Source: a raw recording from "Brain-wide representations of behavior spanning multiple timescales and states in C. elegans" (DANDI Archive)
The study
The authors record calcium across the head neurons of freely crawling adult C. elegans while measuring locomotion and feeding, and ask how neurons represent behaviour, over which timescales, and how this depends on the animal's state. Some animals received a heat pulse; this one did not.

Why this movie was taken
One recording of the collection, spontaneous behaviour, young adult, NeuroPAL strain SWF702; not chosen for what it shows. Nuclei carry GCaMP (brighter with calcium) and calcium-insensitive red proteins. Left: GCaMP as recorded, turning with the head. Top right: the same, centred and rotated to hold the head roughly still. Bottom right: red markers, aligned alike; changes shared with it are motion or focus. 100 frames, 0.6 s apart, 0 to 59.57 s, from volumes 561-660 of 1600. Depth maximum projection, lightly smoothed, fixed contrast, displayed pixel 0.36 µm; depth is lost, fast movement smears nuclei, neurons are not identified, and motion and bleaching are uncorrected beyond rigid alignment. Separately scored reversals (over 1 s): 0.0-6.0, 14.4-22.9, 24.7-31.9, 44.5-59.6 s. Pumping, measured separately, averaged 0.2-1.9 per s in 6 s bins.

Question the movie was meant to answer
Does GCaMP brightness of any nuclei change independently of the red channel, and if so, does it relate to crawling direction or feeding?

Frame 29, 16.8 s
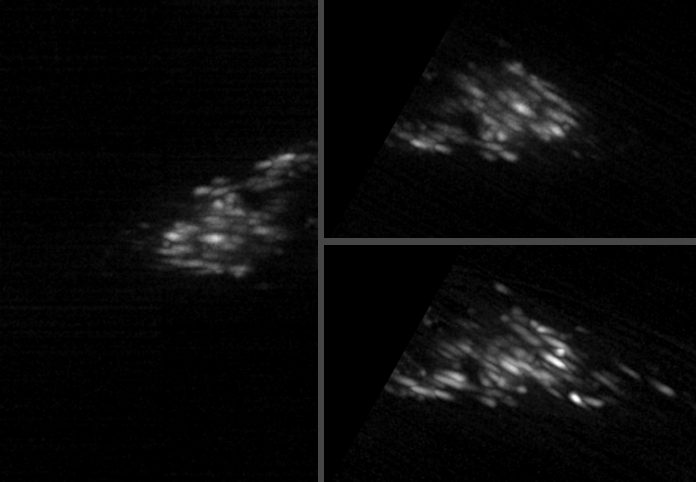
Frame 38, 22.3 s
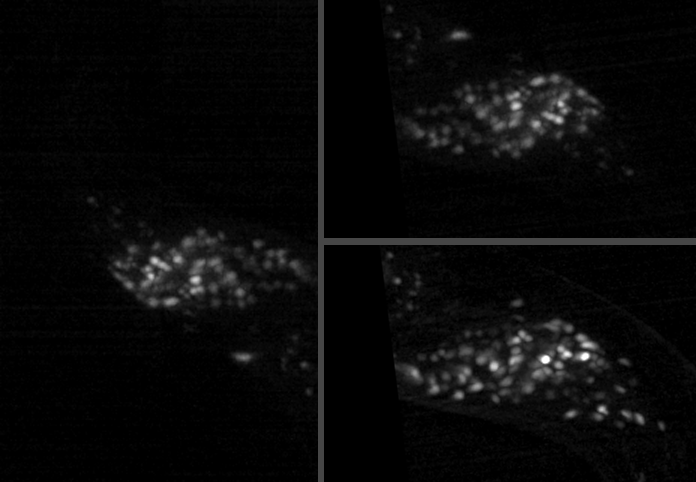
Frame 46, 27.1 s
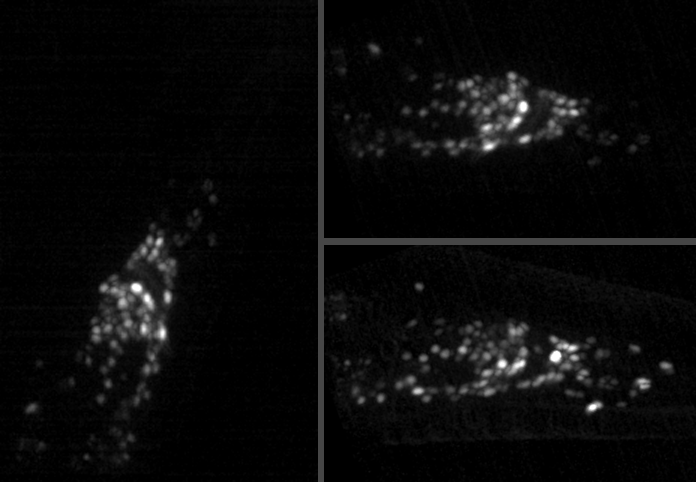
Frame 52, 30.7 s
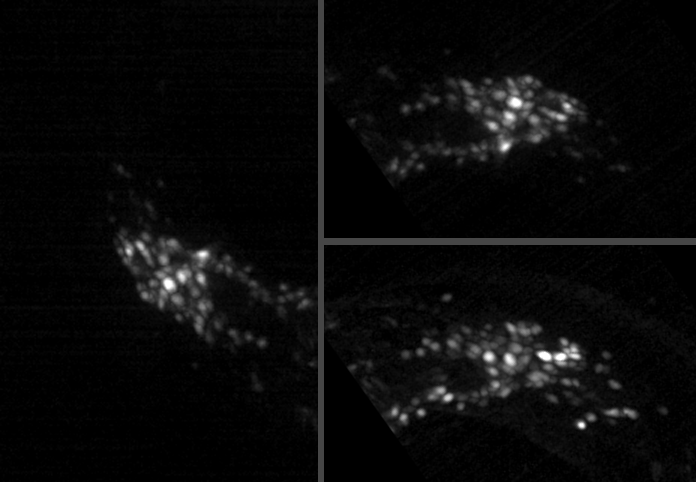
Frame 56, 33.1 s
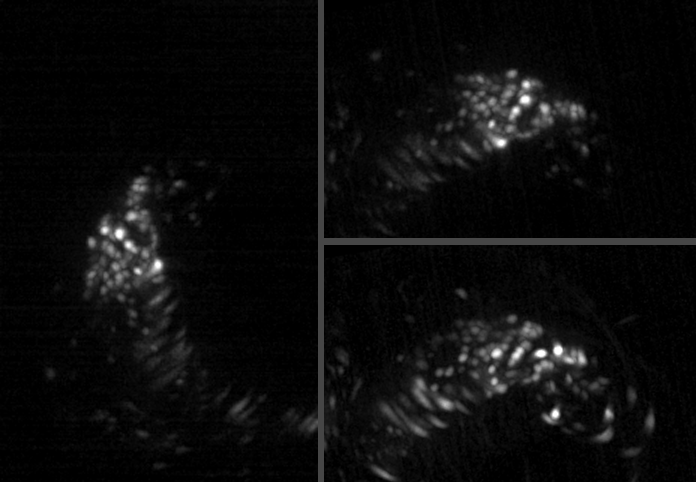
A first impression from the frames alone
Reversal-related nucleus is silent in one near-stop and brilliant in another, so speed alone does not explain its variable recruitment. The ventral-edge nucleus rises promptly in the third reversal, after about 5 s in the fourth, and not clearly in the second. The summary noted that the second included a near stop. The fourth also includes one (55.4-56.6 s), and there the nucleus is among the brightest cells. A near stop during a scored reversal is therefore compatible with both states. The frames also show different postures: in the second pause the nose is strongly flexed ventrally. I infer that recruitment may depend on recent history, posture or the type of reversal. AVA and related cells are known reversal neurons, but a cell that skips a reversal of about 8 s would be less usual. Slow decay after an early rise could keep the cell bright in the second pause.

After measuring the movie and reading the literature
Backing-up worm does not always recruit one neuron
In one worm a calcium-reporting nucleus at the lower edge of the head ganglia was bright in 3 of 4 bouts of backward crawling, stayed dim through one bout of about 8 s at similar average speed, and joined another only after about 5 s.

What could not be tested comes first: the nucleus was not identified, depth is lost, velocity is known only as 3-s means, and only four reversals of one worm are in the clip.

When C. elegans backs up, command and turn-related neurons normally become active. The first reader saw a ventral-edge nucleus that joined some reversals and not others. That is confirmed: it is bright in 3 of 4 reversals and dim in 1. Its green/red ratio is 1.40 in the first, 0.66 in the second, 1.10 rising to 1.41 in the third, and 0.65 for 5 s before 1.46 in the fourth. The brightest ventral-edge spot, whatever its identity, shows the same. Among 24 spots measured alike, only this one rises at least 1.8-fold in both comparisons, and 3 rise at least 1.5-fold; the median spot hardly changes between reversals 2 and 3 (1.06).

Projection could mix cells or shade the ventral side. Red-matched frames still differ twofold (0.62 versus 1.39) and a bright reference stays flat in reversals, but a ventral-row spot intended as a control also nearly doubled from reversal 2 to 3. An optical contribution is therefore unlikely, not excluded.

The reader's argument from a pause fails. The stage follows the head, and mean velocity around the alleged stop is about -0.05 mm/s. The conclusion that speed is not enough survives for these events: reversals 2 and 3 have similar mean speeds, and the fastest stretch is dark.

Posture at the moment does not explain it either: at equal ventral bend the ratio is 0.63 in reversal 2 and 1.26 when recruited. Posture at onset might matter, since both observed onsets accompany a relaxing bend, but early reversal 4 began with a modest bend and no rise. The kind of reversal, the following turn or slow recruitment remain possible; none was tested.

In another worm, rec_16049392, a ventral-edge pair joins two of three reversals 4-6 s late. Complete absence through a reversal of similar length was seen in none of four other movies, three of which were inconclusive.

The source article could not be read. The nearest opened paper, PMC8439659, already reports neurons active in some reversals but not others; PMC7338056 ties AIB and RIV to whether a turn follows, and PMC13246447 ties SAAV to turn direction. What remains new is one unidentified example. The labelled traces in the archive would settle its identity and the predictor.

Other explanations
(1) Posture at the moment: counted against by the bend-matched comparison (0.63 versus 1.26), brightness in flexion at 30-34 s, and dimness at 21-27 degrees at the start of reversal 4. Posture as an onset gate with later persistence is not excluded: both observed onsets (2 of 2) occur as ventral bend falls, and it stays mostly 30-50 degrees in reversal 2. Correlation within reversals is r=-0.40, best -0.59 at lag 2 frames out of 9 lags tried, so the latter is selected. About 30%.
(2) Projection, roll or crowding artefact: depth is lost and local red falls 15-35% in reversal 2. Against: red-matched values still differ twofold and the bright reference is flat in reversals. For: a ventral-row spot that I had meant as a control also nearly doubled (0.51 to 1.01), so a ventral-side optical effect or mixed cells cannot be ruled out; that spot changes little in reversal 4 in that measure (0.74 to 0.76) but does in the other (0.39 to 0.66). About 12%.
(3) Time-dependent slow recruitment: fits reversal 4 and 2 reversals in rec_16049392; fits here only if reversals 2 and 3 are one broken bout. About 25%, overlapping with the main explanation.
(4) Carry-over from an earlier rise into the claimed pause: possible; the pause is unproven.

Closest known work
PMC8439659 (opened, passages), nearest: whole-brain recording in moving worms, explicitly reports neural signals for 'some reversals but not others' and suggests context as the reason. New here is only one visible example: an unidentified ventral-edge nucleus, 1 missed and 1 delayed of 4 reversals. PMC7338056 (opened, passages): AIB ramps faster in reversals ending in turns and RIV is quiet when no turn follows; identified cells, so a stronger result. PMC11326294 and PMC13246447 (opened, passages): reversals are heterogeneous, SAAV is higher before ventral turns, head-bending tuning remaps with direction. PMC8570696 (abstract only): RIM lengthens reversals.

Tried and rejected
Loss of the cell in reversal 2: rejected by the identity-free strip maximum, red signal and red-matched values. Mean speed as cause: rejected for these events. Posture at the moment: rejected by matched frames. My earlier statements that blob B joins as one ensemble and that blob D is a reversal signal present in reversal 2 are withdrawn as firm claims: B lags in early reversal 3 (0.43) and the nearest automatic spot changes only 1.34- and 1.43-fold; D is only 0.71 in reversal 2 against 0.60 in the adjoining gap, in a crowded region. Ventral-row control was not flat (see rivals). The bright reference dipped to 1.02 in the second forward run. Near stop: unsupported. Three movies: inconclusive. Source paper unavailable.

